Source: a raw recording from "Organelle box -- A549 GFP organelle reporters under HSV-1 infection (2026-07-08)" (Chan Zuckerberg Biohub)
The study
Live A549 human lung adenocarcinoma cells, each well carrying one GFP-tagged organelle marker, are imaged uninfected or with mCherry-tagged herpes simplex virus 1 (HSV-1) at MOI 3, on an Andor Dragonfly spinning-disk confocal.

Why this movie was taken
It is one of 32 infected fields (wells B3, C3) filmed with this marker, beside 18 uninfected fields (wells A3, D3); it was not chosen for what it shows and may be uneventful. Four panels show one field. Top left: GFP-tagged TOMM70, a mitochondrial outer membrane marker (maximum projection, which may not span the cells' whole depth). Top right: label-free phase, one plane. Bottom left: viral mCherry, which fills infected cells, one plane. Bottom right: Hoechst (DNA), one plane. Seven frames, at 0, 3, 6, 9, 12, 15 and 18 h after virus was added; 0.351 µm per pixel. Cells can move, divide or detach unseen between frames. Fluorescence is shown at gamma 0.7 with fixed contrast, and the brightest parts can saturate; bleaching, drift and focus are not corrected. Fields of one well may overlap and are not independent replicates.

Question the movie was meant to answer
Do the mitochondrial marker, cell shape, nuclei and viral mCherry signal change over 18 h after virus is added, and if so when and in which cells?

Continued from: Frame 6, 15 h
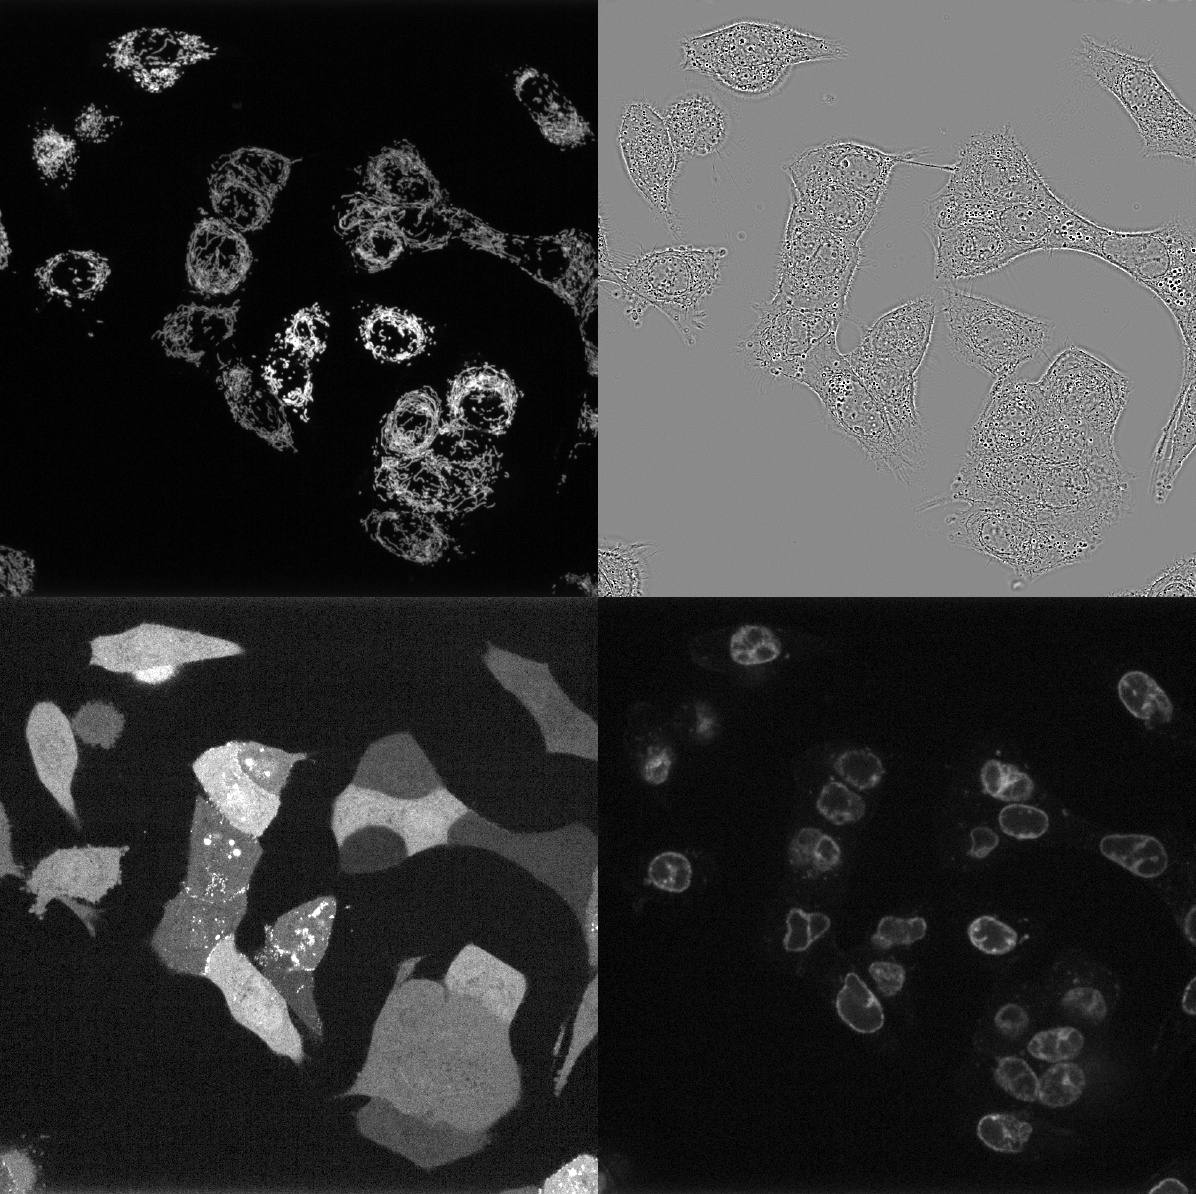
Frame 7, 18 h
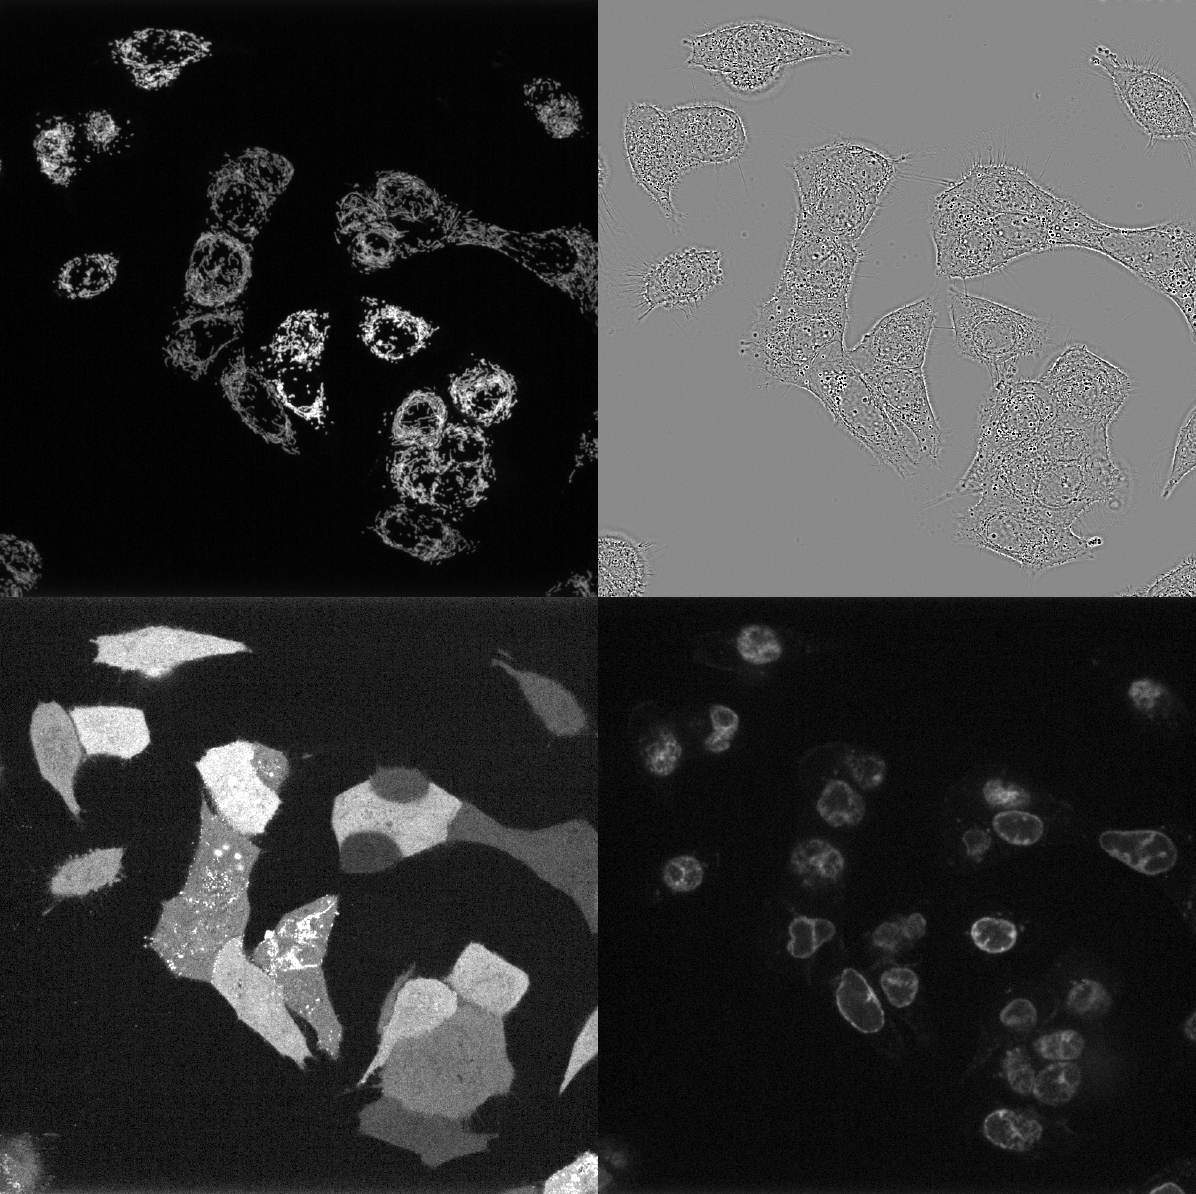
Viral expression now climbs mainly in late starters, while several early cells have reached a plateau. The rounded cell of the left pair, weak at 15 h, has flattened and become one of the brightest, with chromatin outlining dark nuclear compartments. The left pair's elongated cell, the isolated left cell and the brightest cell of the right-hand group hold steady.

The crescent cell is the last to start: a faint mCherry haze, about a fifth above its surroundings, now follows its outline. Its chromatin rim and scattered short mitochondria therefore probably belong to an infection whose reporter lagged behind the nuclear change.

In the lower cluster, the former hole outshines the central mass across a sharp border, so it had not fused. The mass still holds three nuclei in near-even mCherry, which keeps fusion there likely but unproven.

Margins retract in the isolated left cell and the upper-right cell, probably as adhesion and cytoskeleton weaken, but no rounding wave or lysis is visible. Puncta spread further in the lower left-column cell and the cell below the central one.

Mitochondria remain uncoupled from mCherry: bright upper-edge and left-column cells keep tubules, while the upper pair, left pair and the dimmer upper-right cell have short pieces. Total TOMM70 signal is about half that at 0 h; uninfected fields held theirs.

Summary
HSV-1 delivers its DNA to the nucleus, where it is transcribed and replicated, and viral mCherry reports when that expression becomes detectable. From 0 to 3 h these A549 cells showed no reporter, while TOMM70-marked mitochondria lengthened. By 6 h a few cells were positive and many, mostly dark, had pulled in their margins. By 9 h most cells expressed mCherry at very unequal levels, and by 15 h all but one did; that one, the crescent cell, became faintly positive at 18 h. This stagger fits differing viral dose and intracellular delay, although later spread could contribute to the last cells. Some late starters overtook early ones, which had levelled off by 15 to 18 h. From 9 h, chromatin moved to the nuclear rim or framed dark compartments, consistent with viral replication compartments enlarging, though no viral DNA marker confirms this. From 12 h mitochondria shortened in several cells, while other strongly positive cells kept tubules. Total TOMM70 signal halved by 18 h. Some cells had retracted by then, but most remained attached, with no visible wave of rounding or lysis. Sharp mCherry borders separate most neighbours; one three-nucleus mass in the lower cluster is the best candidate for fusion.

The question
Largely yes. mCherry is absent at 0 and 3 h, present in a minority at 6 h, in most cells at 9 h and nearly all by 15 h. Nuclei change clearly, with chromatin rimmed or compartmented from 9 h and more widely later; none of three uninfected fields (two wells) shows this, and their cells keep dividing. Cell shape changes early: cell-covered area shrinks between 3 and 9 h here, with retraction again at 18 h in the isolated left and upper-right cells, whereas uninfected cells keep spreading. Mitochondria lengthen at 3 h in all three infected fields examined and in no uninfected field, then fragment in some cells, earliest the central cell at 9 h and more widely at 12 h, without tracking mCherry. TOMM70 total falls by about half in the infected fields and stays level in the uninfected ones; bleaching alone does not explain that difference, but cell thickening and field-to-field differences could add to it. Because the inoculum itself has no control here, the changes before reporter onset cannot be tied to viral replication.

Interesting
1. The crescent cell develops rimmed chromatin from 12 h and broken mitochondria from 15 h, yet mCherry becomes just detectable only at 18 h. The order is firm, and rimming in the absence of reporter was not seen in uninfected fields, so infection with a lagging reporter is likely. Why it lags is unknown; staining for ICP4, ICP8 and viral DNA would show whether replication ran ahead of the reporter.

2. Mitochondria lengthen before any reporter and shorten from 12 h in some cells but not others. The very bright TOMM70 cells fragment, but so do the upper pair and the dimmer upper-right cell, so high tag expression is not required. Other work on HSV-1 found elongated mitochondria at 8 to 12 h (PMC11045090) and fragmentation in another cell type (PMC8609356). Confidence in the sequence is moderate, in its cause low; inactivated virus, a DRP1 block and endogenous TOMM70 staining would test it.

3. Bright mCherry puncta are clear by 9 h in the upper-edge and central cells, then accumulate mainly in a subset of neighbours, while some equally or more strongly positive cells stay nearly smooth. Lysosomal accumulation or uptake of neighbours' material is possible. The pattern is clear, its identity unknown; LAMP1 labelling, uptake inhibitors and mixing differently tagged cells would test this.

